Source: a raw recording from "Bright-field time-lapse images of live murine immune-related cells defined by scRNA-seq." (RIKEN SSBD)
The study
The depositors filmed single live mouse cells in bright field, then isolated each with an automated cell picker and profiled it by single-cell RNA sequencing, which gave its type. One set covers three cell lines (T cell, leukemia, hematopoietic progenitor); the other covers primary CD4+ T, CD8+ T and B cells from blood.

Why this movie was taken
It is one of many recordings in a collection that pairs a cell's label-free appearance over time with its sequencing-defined type. This cell was assigned to the T cell line; the three lines were probably imaged as a mixture (inferred from the file name). Greyscale transmitted light, Nikon Ti2-E, 20x objective, one focal plane; brightness is optical contrast and depends on focus, not a reporter. 30 frames, 1 min apart, 0 to 29 min. The field is a 32 x 32 µm crop, enlarged 4x to 0.08 µm per pixel, so fine detail is limited. It appears re-centred on the cell in each frame, so travel cannot be read. Any other cell in view is of unknown type. No treatment is recorded; medium, temperature and substrate are unknown.

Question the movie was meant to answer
What do the outline, size and internal texture of this cell look like from minute to minute, and do they change over 29 min?

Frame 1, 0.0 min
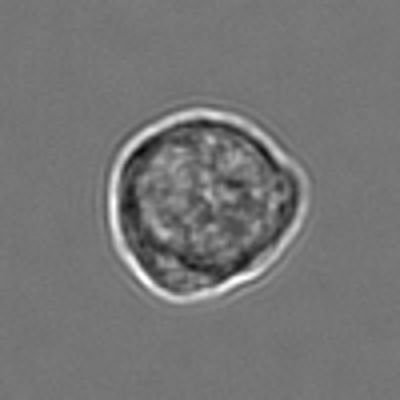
This is a single cell of a mouse T cell line, filmed unlabelled, so contrast comes from refractive differences and focus. A proliferating lymphoid cell is mostly nucleus, with a thin shell of cytoplasm holding mitochondria, vesicles and ribosomes. Beneath the membrane, an actomyosin cortex sets the outline: cortical tension rounds the cell, while local actin assembly, or local weakening of the cortex under internal pressure, lets the surface bulge. In other T cells such protrusions turn over within seconds to minutes, so one-minute sampling should catch slower remodelling but miss fast ruffles. The recording asks how stable this cell's outline, size and texture are before sequencing.

At the start the cell is intact and about 15 to 16 µm across, large compared with a resting T cell and consistent with a growing line. It is rounded but not relaxed into a sphere: it bulges at two places, with a shallow, flattened stretch of surface between them. A broad, mottled central region about 11 µm wide is probably the nucleus, its patches perhaps chromatin and nucleoli, though overlying organelles could contribute. Granular cytoplasm fills the lower bulge, outside a dark arc that may be the nuclear edge. The cell shows no cleavage furrow, extensive blebbing or shrinkage, so it appears viable and not undergoing cytokinesis.

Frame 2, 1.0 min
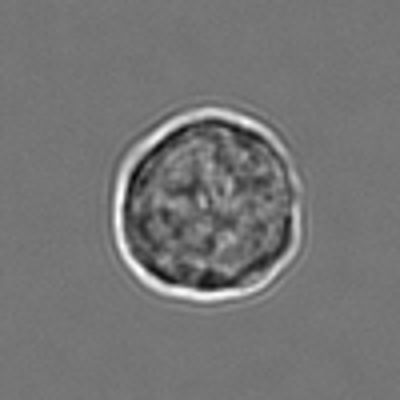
The cell has pulled in both bulges within one minute and become rounder, so its outline is being actively remodelled. It now measures about 15 to 15.5 µm across, slightly narrower than before. Actomyosin tension, with actin re-forming beneath the bulged membrane, probably drew these regions back. Their cytoplasm could then be redistributed around the nucleus without any loss of volume. Rolling of the cell, which would turn the bulges out of view, is an alternative.

The granular pocket in the lower bulge has gone, and the dark arc that bounded it no longer stands well inside the edge. Meanwhile the formerly flattened stretch between the bulges now curves outward over a thin, pale crescent of probable cytoplasm, while the opposite shoulder has flattened. Tension is therefore still uneven around the cortex. The mottling has also rearranged across the whole interior; organelle movement, nuclear rotation or a focus change could explain this, so it need not mean chromatin reorganisation.

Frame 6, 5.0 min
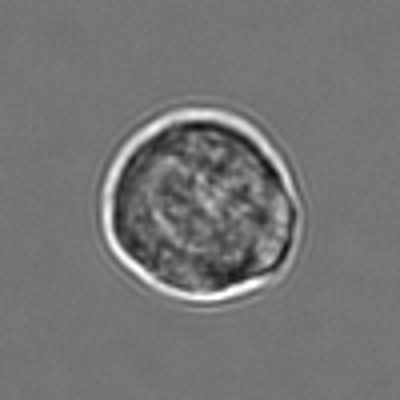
The T cell keeps putting out shallow bulges and taking them back, so the rounding at 1 min was only a passing phase. The most prominent bulge is first a broad granular flank, then a small blunt point about a quarter-turn away. At 4 min a swelling stands on the side opposite the first flank, while the edge near the site of the 1 min crescent has also begun to rise. By 5 min that rising edge is the main bulge, about 0.7 µm beyond the mean outline, with a pale, granular pocket of cytoplasm set off by a slight indentation. At least this bulge therefore builds over more than one minute at one place.

Local cortical weakening, with contraction elsewhere pushing cytoplasm outward, would explain these pockets, and actin rebuilding could then retract them. One-minute sampling cannot show whether the earlier bulges are one travelling around the cortex or separate ones, and rolling could contribute. The cell remains about 15 to 16 µm across, giving no sign of swelling or shrinkage.

Inside, a curved pale boundary appears intermittently and may be the nuclear edge; its shifts suggest nuclear movement or rolling, although focus could also alter it.

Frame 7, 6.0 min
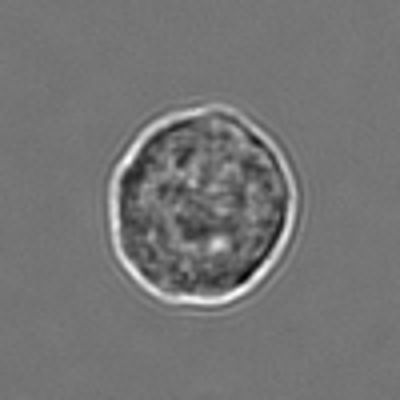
The T cell has withdrawn the 5 min pocket within a minute, and the cortex now runs smoothly across that site with no indentation. This fits a bulge that is retracted once actin and myosin rebuild beneath its membrane, although neither is visible here and rolling could also hide a pocket. A small blunt peak, with paler cytoplasm beneath it, has meanwhile appeared roughly a quarter-turn away, and a slight notch marks the opposite shoulder. The weak or protrusive site has therefore changed again, with no lasting front or rear evident.

The cell is now slightly elongated, about 15 by 16 µm, which suggests redistribution of its contents rather than a change in volume. The curved boundary seen at 5 min is no longer clear, and a compact bright spot has appeared in the interior. The spot could be a vesicle or lipid droplet brought into the focal plane by movement or rolling; one frame cannot show that it newly formed.

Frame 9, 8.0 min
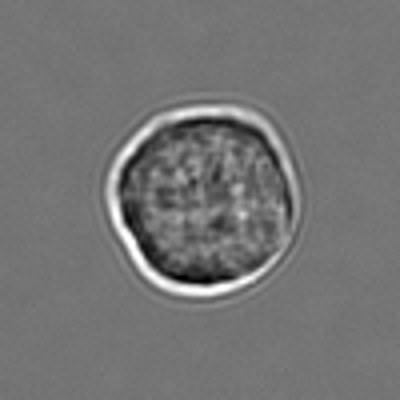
The T cell again moves its shallow bulge to a new place instead of stabilising a front. By 7 min it has flattened the 6 min peak into a smooth curve, while a blunt corner stands out on the opposite side. By 8 min that corner is rounded off, the flank beside it is flattened and slightly dented, and a low shoulder with a thin rim and pale contents protrudes across the cell from this flank. Contraction along the flattened flank could push cytoplasm toward a softer stretch of cortex, though rolling remains possible. The cell has lost its elongation, at about 15.5 by 15 µm, with no clear change in size.

The curved inner boundary returns at 7 min and fades by 8 min. The bright spot is gone by 7 min, and two smaller ones are visible at 8 min, consistent with organelles entering and leaving the focal plane. The thicker edge at 8 min probably also reflects a change in focus or cell height, so the finer texture need not mean reorganised contents.

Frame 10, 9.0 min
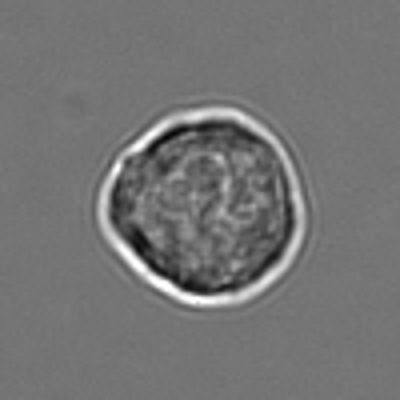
The T cell pushes out a new bulge beside the flank that was flattened at 8 min, so the next protrusion forms next to the taut stretch rather than across from it. The bulge holds dark, granular cytoplasm and sits between a sharp notch on one side and the still-flattened flank on the other. This fits a locally weakened cortex yielding between two stiffer or contracting regions, although local actin-driven protrusion is possible. The low, thin-rimmed shoulder of 8 min has merged into an evenly edged contour, so it has probably been reinforced or rolled out of profile.

The cell's outline is broader, about 16.5 by 16 µm. Slight flattening or a focus change could explain this, so one frame does not establish swelling.

Inside, the curved boundary returns as an arch about 4 to 5 µm wide, too small to enclose the whole nucleus. It may be a fold or lobe of the nuclear envelope, which would refine the earlier "nuclear edge" reading. The two bright spots are no longer distinct, as expected if they left the focal plane.

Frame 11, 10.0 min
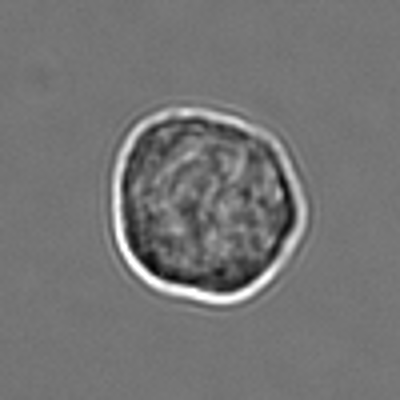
The T cell has withdrawn the 9 min bulge within a minute and now pushes out the stretch beside it, so its protrusive site shifts only partway around the cell. The tip of the old bulge has moved in by about 1 µm and its site is smooth, as expected if actomyosin reinforced that cortex. The notch at its margin has turned outward by about 0.8 µm into a broad, rounded corner, now the farthest-projecting part of the cell and about 6 to 7 µm along the edge from the old tip. Cytoplasm squeezed from the retracting bulge into softer neighbouring cortex would explain this; a bulge travelling along the edge, or rolling, could look the same.

The neighbouring flank, flattened at 8 and 9 min, has partly rounded out, so its tension was probably temporary too. Across the cell, a blunt corner stands out between two flatter stretches and a shallow dent sits beside a low swelling. That corner reaches no farther from the cell centre than its site did at 9 min, so flattening beside it, more than outward growth, probably sharpened it.

The cell is about 15.5 to 16 µm across, so the broader 9 min outline was not sustained swelling.

Inside, the pale arch is broken and appears to span about 7 µm. If it is the same structure, a nuclear fold or lobe that is tilting or deforming remains plausible, but a focus change could also alter its apparent width.

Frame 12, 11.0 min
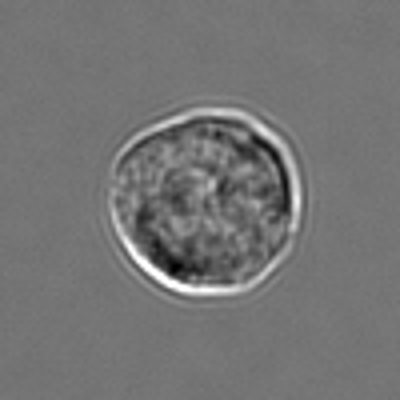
The T cell keeps its main bulge on the same third of its surface, drawing back one part of the 10 min broad corner while letting the adjoining edge out. One shoulder of that corner moves in by about 1 µm, leaving a flattened flank, and the edge about 3 to 4 µm farther along moves out by about 0.3 µm. The protrusion is therefore wandering locally this minute. Across the cell, the smaller blunt corner has been drawn in by about 0.4 µm to a smooth curve, consistent with cortical contraction and repair.

The bulge is a low shoulder with a faint edge and pale, granular contents, next to the newly flattened flank. As at 8 and 9 min, cytoplasm may be squeezed from a taut stretch into softer cortex beside it. A smaller pale pocket also lies near the retracted corner, beside a slight nick and a straight facet, so more than one site may be yielding. Rolling could mimic parts of this.

The cell measures about 15.5 by 15 µm, with no sustained size change. The broad arch is gone; a short curved band and a bright spot lie near the centre. This rapid turnover favours rolling or refocusing over nuclear reshaping.

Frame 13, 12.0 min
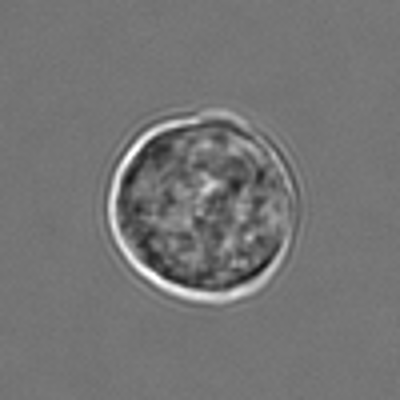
The T cell smooths its 11 min shoulder but puts out a small new cap, so smoothing of the cortex is widespread yet incomplete. The low shoulder and its flattened flank have merged into an even curve, and the nick and facet across the cell have filled out, as expected if tension evened out along both stretches.

The cap is about 4 µm wide and under 1 µm high. A dark line continues beneath it, so it may be a shallow bleb, with membrane lifted off the cortex, although an optical fringe could look similar. Its site did not stand above the mean outline at 11 min and is now about 0.4 µm beyond it, so the cap probably formed within this minute. The flank beside it has flattened, and contraction there could have pushed cytoplasm toward the cap; that flank's edge is faint, so its position is less certain.

A pale curved band now follows the thin-edged flank from inside, possibly the nuclear edge. The central bright spot persists nearby; if it is the same organelle, large-scale rolling is less likely for this minute. The cell stays about 15 by 15.5 µm.

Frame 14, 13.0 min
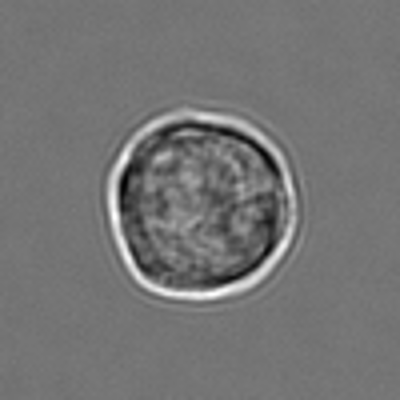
The T cell has taken in the 12 min cap and comes close to round, one of its most even outlines so far, so cortical tension has evened out over most of the surface. The cap's site is now a smooth contour with a continuous dark inner line, which fits a short-lived bleb drawn back onto rebuilt cortex. A low, blunt peak stands beside it, perhaps a new weak spot or the cap's displaced remnant.

The rounding is incomplete. Two stretches on the opposite half are straightened into shallow facets that meet at a rounded corner. One of them ends at a blunt shoulder, where a thin pale strip of probable cytoplasm lies outside a dark inner line. Residual contraction along the facets could have squeezed cytoplasm there, as suggested for earlier bulges, although rolling could also expose it.

The central bright spot is no longer distinct, and an elongated one lies near the edge; their identity cannot be linked. The finer texture and thicker rim suggest refocusing or rolling. The cell remains about 15 µm across, with no sign of volume change.

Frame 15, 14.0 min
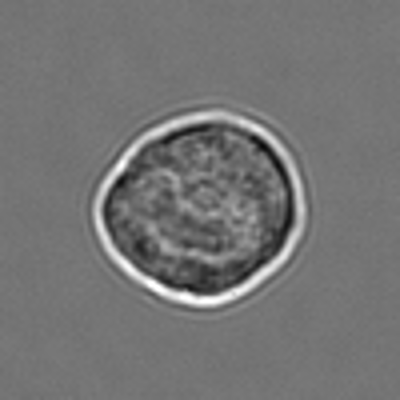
The T cell stretches along one axis within a minute, going from nearly round to about 17 by 15.5 µm, its most elongated outline so far. It pushes out a broad, blunt end holding granular contents, between two straightened flanks, while the opposite end comes to a gentler corner beside another straight flank. Cortical contraction along these flanks could have squeezed cytoplasm toward both ends, more strongly into one. Two opposed ends do not yet make a stable front and rear. The larger outline might suggest swelling, but slight flattening, a tilt or refocusing would also enlarge it.

The pale strip at the 13 min shoulder has gone and a dark inner edge runs smoothly there, consistent with retraction or rolling.

Inside, a curved pale band about 9 µm long now lies roughly 3 µm within the edge, with darker granular material outside it. This suits a nuclear edge bordering cytoplasm better than the earlier small arches did. A second, sinuous line nearer the middle may be an envelope fold. Nuclear movement, rolling or a focus change could have exposed both.

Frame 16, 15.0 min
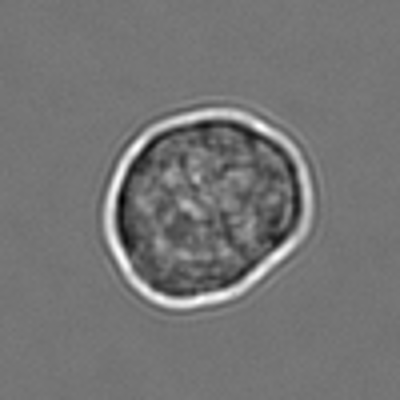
The T cell stays stretched for a second minute but swings its long axis by about 40°, so the elongation persists without becoming a fixed front and rear. It withdraws the broad blunt end of 14 min, leaving a smooth, wide curve, as expected if actomyosin reinforced and drew in that cortex. The former gentler corner has become a rounded lobe, bounded by a slight dent on one side and a long flank, straight to faintly concave, on the other. A second rounded corner projects just as far at that flank's other end, so the two now mark the ends of the cell. The flank was already straight at 14 min and is now flatter still, so contraction there has probably strengthened, squeezing cytoplasm into both ends. Its persistence argues against large-scale rolling this minute, and part of the mottling also keeps its layout.

The cell measures about 17 by 15 µm and its outline covers slightly more area than at 14 min. Flattening against the substrate or a focus change could explain this, so it does not establish swelling.

Inside, the long pale band has broken into patches and short dark lines, with a bright elongated body near the centre. Refocusing or nuclear movement could explain this, leaving the nuclear-edge reading unconfirmed.

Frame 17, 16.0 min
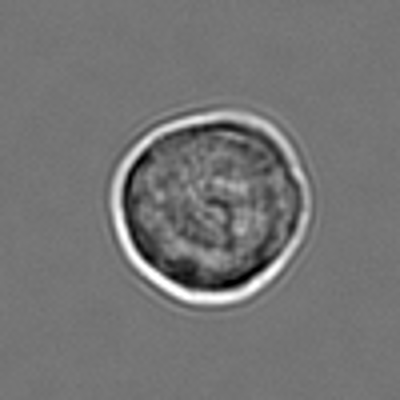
The T cell draws its 15 min lobe most of the way back and rounds up, so the elongation held at 14 and 15 min relaxes within the next minute. The long straight-to-concave flank beside the lobe now bows outward, which suggests that its contraction has eased and cytoplasm has flowed back behind it. That supports reading the flank as temporarily taut, although rolling could also have turned it from view. A low, thin-edged cap about 4 µm wide remains at the lobe's site, with a sharp nick at one margin. It may be a remnant or a small bleb over soft cortex, as suggested at 12 min. The rounded corner at the flank's other end has been taken in, leaving a straighter stretch beyond it.

The cell is about 15.5 to 16 µm across, with no sustained size change.

Inside, a hooked dark line about 5 µm long now surrounds a finely striped patch near the centre, possibly a nuclear fold or indentation. The bright elongated body is no longer distinct. Nuclear rotation, rolling or refocusing could explain both.

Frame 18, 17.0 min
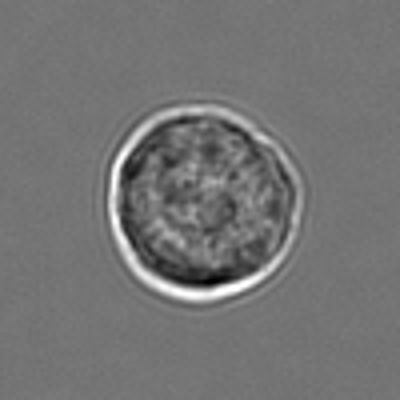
The T cell pulls in the shoulder next to its low cap, so the cap's step now runs farther along the edge although the cap itself does not advance. The nick at one margin lies about 4 µm farther along, and the edge there has moved inward by about 0.6 µm; the cap's own edge stays within about 0.1 µm of its 16 min position. This fits contraction of the adjoining cortex better than a spreading bleb, which should push outward. A thin, paler strip of probable cytoplasm lies inside the cap's faint edge, partly bounded by a dark inner line, so membrane lifted off the cortex remains possible, as does rolling. In Arp3-depleted cytotoxic T cells, blebs expanded in about 19 s and retracted in about 32 s (PMC7028084), so caps seen one minute apart need not be the same bleb.

Elsewhere, the facets opposite the cap have rounded out, consistent with easing or evening of tension. The cell remains about 15.5 µm across, without sustained volume change.

Inside, the hooked line and stripes have given way to a smooth, rounded patch about 3 µm wide with a dark arc along one side. It may be a nucleolus or the same nuclear fold at another focal level; its identity is uncertain.

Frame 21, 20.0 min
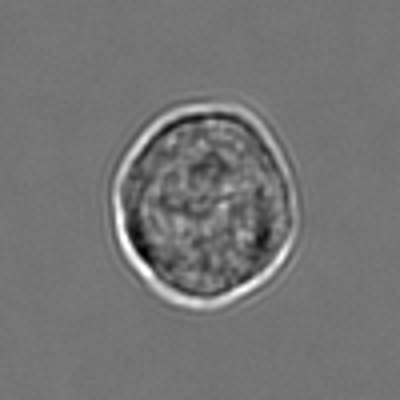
The T cell withdraws its low cap by 18 min, leaving a smooth, continuous edge there about 0.5 µm farther in, and then holds an elongated shape for several minutes. Rebuilt cortex probably pulled the cap in, although rolling could have hidden it. By 18 min straight flanks meet at a blunt corner elsewhere, and at 19 min the outline softens slightly, with a low, soft-edged swelling near that corner. By 20 min four straightened flanks leave two broad, rounded ends and two gentler side corners. The long axis turns somewhat, but the cell stays about a tenth longer than wide and each outline resembles the one before. Contraction along several stretches would squeeze cytoplasm into the regions between them, and here the pattern probably persists instead of resetting each minute. Two matched ends still do not make a single front.

The cell measures about 16.5 by 14.5 µm, so it has changed shape without sustained growth or shrinkage.

Inside, the 17 min rounded patch is lost by 18 min. At 20 min a curved boundary on one side and dark patches on the other lie 2 to 2.5 µm within the edge, bracketing a region about 10 µm wide. This fits a nucleus with cytoplasm filling the side corners, but focus leaves that tentative.

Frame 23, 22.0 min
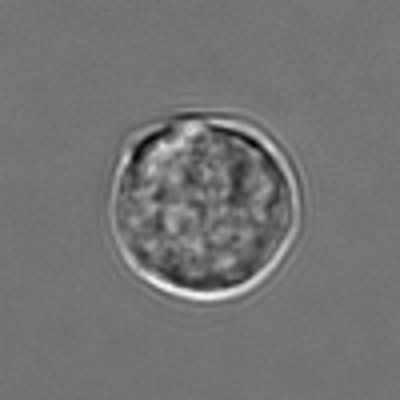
The T cell tightens further at 21 min along much the same axis as at 20 min, then rounds up by 22 min, ending an elongation held since 18 min. At 21 min two dented flanks isolate a blunt lobe on one side corner, while the end beyond it flattens. This supports contraction squeezing cytoplasm between taut stretches, sustained here for several minutes and released within about one. By 22 min the lobe and dents have merged into an even curve, probably as tension evened out, though rolling could contribute.

Rounding is incomplete: a low, thin-edged shoulder about 4 µm wide remains, with a dark line beneath it. Beside it, the dark inner edge is interrupted for 2 to 3 µm by a bright spot. This could be a small bleb above or below the focal plane, or a vesicle against the cortex; secretion or membrane rupture cannot be inferred.

The cell changes from about 16.5 by 15 µm to 15 µm across, within its earlier range. Its bright outer rim loses about a third of its contrast, so focus or cell height has changed; the coarser mottling and the lost nuclear bracket probably reflect this, or rolling.

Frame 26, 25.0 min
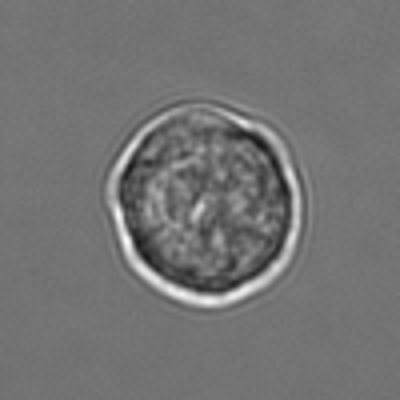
The T cell continues its cycle of contraction and relaxation. By 23 min it has withdrawn the thin-edged shoulder and closed the interrupted inner edge, which supports a small bleb or passing vesicle over lasting membrane damage. Its outline meanwhile becomes angular, with one flank dented between two corners, so contraction has probably risen along several stretches. By 24 min the dent has rounded out, and a low shoulder with pale contents stands near the 22 min shoulder's site. That cortex may have weakened again, though rolling could bring another region there. By 25 min this site is a straight flank, and a broad, pale-filled end bulges beside it, bounded on its other side by a dent, as if cytoplasm were squeezed between taut stretches.

The cell measures about 15.5 by 16.5 µm, without sustained swelling.

A pale curved band lies 2 to 3.5 µm inside the same flank at 24 and 25 min, modestly supporting a nuclear edge. The bright 2 µm rod near the centre at 25 min could be an organelle or an envelope fold.

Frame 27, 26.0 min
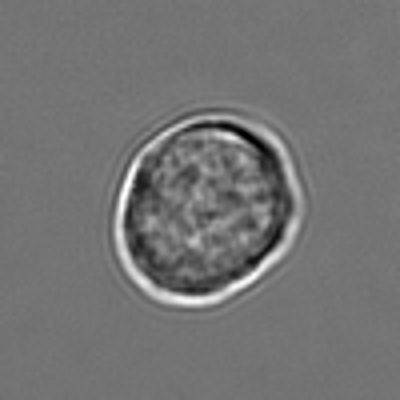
The T cell takes in its broad 25 min end and tightens along one axis, so contraction now shortens the same side of the cell that was bulging a minute ago. The pale-filled end and the dent bounding it have become one smooth curve, and the small corner on the neighbouring side has rounded out. Across the cell, one flank has straightened and dented slightly, facing another fairly straight stretch. Paired contraction there would narrow the cell and push cytoplasm toward its ends, including a soft-edged blunt corner beside the dented flank. Rolling could contribute.

The cell measures about 16 by 13.5 to 14 µm, its narrowest so far. A taller shape or tilt could explain this without volume loss.

A thick dark crescent lined by a pale arc now lies beneath the retracted side. It may mark compacted cytoplasm or the nuclear edge pressed near the cortex, although focus can create such a pair. The pale band and rod have gone, so neither proves to be a lasting landmark.

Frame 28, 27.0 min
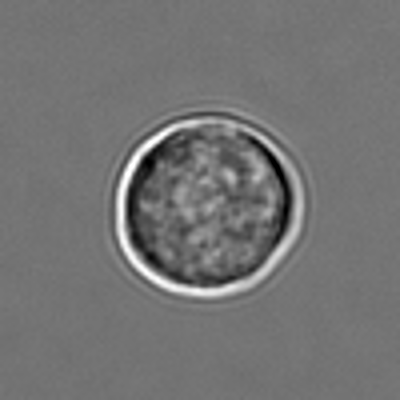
The T cell rounds up again, mainly by drawing in the two ends it extended at 26 min, so the paired contraction that narrowed it has partly eased within a minute. Its long axis shortens by about 1 µm and its short axis widens by less than 0.5 µm, leaving it about 15 by 14.5 µm. The outline now covers its smallest area so far, about 12% less than at 25 min. A taller, more spherical shape could explain this without volume loss, as could a focus change. The dented flank has filled out but remains fairly straight, and the blunt corner beside it is now a low curve, so some uneven tension probably persists at the same cortex. Rolling could contribute.

Across the cell, the thick crescent and pale arc have been replaced by a thinner dark edge, interrupted for about 3 µm by a pale, granular patch. Cytoplasm or a vesicle may lie against the cortex there, but the outer contour is continuous, so nothing suggests rupture. The crescent's loss weakens its reading as a nucleus pressed near the cortex, since refocusing or rolling explains it as well. The rearranged interior mottling shows no lasting nuclear landmark.

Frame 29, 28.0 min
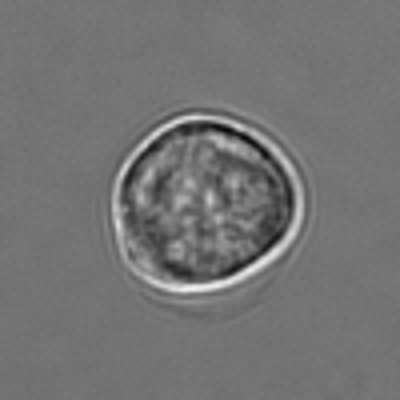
The T cell tightens again after its brief rounding. The flank that stayed fairly straight at 27 min is now longer and flatter, so tension probably rose again along the same cortex. It faces another straightened stretch, and cytoplasm has probably been squeezed into the blunt corner at one end and a broader pocket at the other. That pocket holds pale, granular contents, with the dark inner edge displaced about 2 µm inward. The cell measures about 15.5 by 13.5 to 14 µm, within its earlier range.

Just outside the flattened flank, a faint arc stands up to about 2 µm from the main edge and rejoins it at both sides. It may be a thin bleb or membrane sheet out of focus, though an optical fringe remains possible.

The interrupted inner edge is continuous again, supporting a transient cytoplasmic patch or vesicle. A pale band lies nearby, backed by a dark line, possibly the nuclear edge. Rolling or refocusing could explain both.

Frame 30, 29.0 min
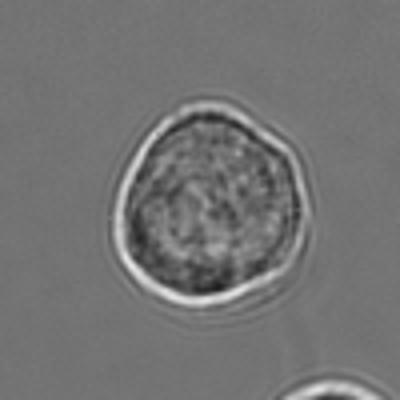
The T cell relaxes the contraction that shortened it at 28 min, but ends the recording angular rather than round. Its short axis lengthens by about 1 µm and its outline covers about an eighth more area, at about 15.5 by 16.5 µm, within the earlier range; flattening or refocusing could explain so fast a gain. A blunt end now projects between a straight flank and a slightly dented one, as if cytoplasm were squeezed between taut stretches. The granular pocket of 28 min has become a smooth edge, while a pale, thin-edged shoulder stands at the far end of the still-flattened flank. Cytoplasm may have shifted along that flank, though rolling could contribute.

Another cell has come within about 8 to 9 µm; which cell moved cannot be read. The faint arc outside the flattened flank now resolves into several nearly parallel lines on the side facing this neighbour, and a faint dark band spans the gap between them. The lines could be an optical fringe, but thin, out-of-focus membrane processes reaching between the cells are also possible, so contact cannot be excluded.

The pale inner band is lost and the mottling is finer, leaving the nuclear edge unresolved.

Over 29 min, the cell has repeatedly reshaped its cortex without a lasting front, sustained volume change or division.

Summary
This T-line cell appears to be governed by a contractile actomyosin cortex around a large nucleus. Where the cortex tightens, the surface flattens; where it softens, or where actin pushes, cytoplasm bulges outward. Neither actin nor myosin is visible, so this mechanism is inferred, and rolling could mimic some changes.

The cell starts with two bulges at 0 min and withdraws both by 1 min. It then repeatedly forms and retracts shallow bulges, often within a minute. A granular bulge at 9 min is drawn in at 10 min while the notch beside it pushes out, and the main bulge stays on that third of the cell at 11 min. The cell is nearly round at 13 min, elongates to about 17 by 15 µm at 14 min, stays as long at 15 min with its axis turned by about 40°, and relaxes by 16 min. A low cap, left at 16 min, is gone by 18 min. From 18 to 21 min the cell holds an elongated form, then is nearly round at 22 min. From 26 to 28 min one flank stays taut to varying degrees while the cell narrows, rounds and narrows again. It ends angular at 29 min, intact and undivided, with a neighbour 8 to 9 µm away and a faint dark band across the gap.

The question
The movie answers this partly. The outline is clearly dynamic: rounded but uneven, with bulges or dents usually under 1 µm. On average almost no resemblance survives two minutes, but similar shapes persist at 18 to 21 min and 26 to 28 min. Size shows no sustained trend: the cell is mostly 15 to 16.5 µm across, with brief extremes of about 17 µm (14 and 15 min) and 13.5 to 14 µm (26 and 28 min). The area within the outline stays within about 10% of its mean; it is smallest at 27 to 28 min and recovers by 29 min, although volume cannot be measured from one plane. Texture is mottled throughout, but successive frames usually resemble each other no more than frames of an unrelated cell do, even after allowing for rotation in the plane. Simple in-plane rotation is therefore not supported; focus, out-of-plane rolling and true internal movement cannot be separated, so texture change remains unresolved.

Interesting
1. The cell often bulges beside flattened or dented flanks (9, 11, 14, 21, 25 min), and its protrusive site keeps moving, sometimes only to neighbouring cortex. Local contraction may push cytoplasm into softer cortex without establishing polarity. Confidence is moderate for the pattern, which is partly geometric because any bulge looks flat-sided, and low for the mechanism. Imaging F-actin and myosin every few seconds, with and without myosin inhibition, would test it; a surface landmark would exclude rolling.

2. Thin-edged caps, some with a dark line beneath them, appear at 12, 16 to 17 and 22 min. They could be shallow blebs, with membrane lifted off the cortex. Confidence is low because optical fringes look similar and the 17 min cap did not advance. In Arp3-depleted cytotoxic T cells a bleb expands and retracts in under a minute, while control cells showed none (PMC7028084), so one-minute frames could miss whole blebs. Membrane and F-actin labels in fast z-stacks should show membrane separating first and actin returning later.

3. Curved inner bands come and go, including an arch 4 to 5 µm wide at 9 min and a longer band at 14 min. They could show a folded or lobed nucleus turning within the cell. Confidence is low; live DNA and nuclear-envelope labels in z-stacks would distinguish folding, rotation and refocusing.

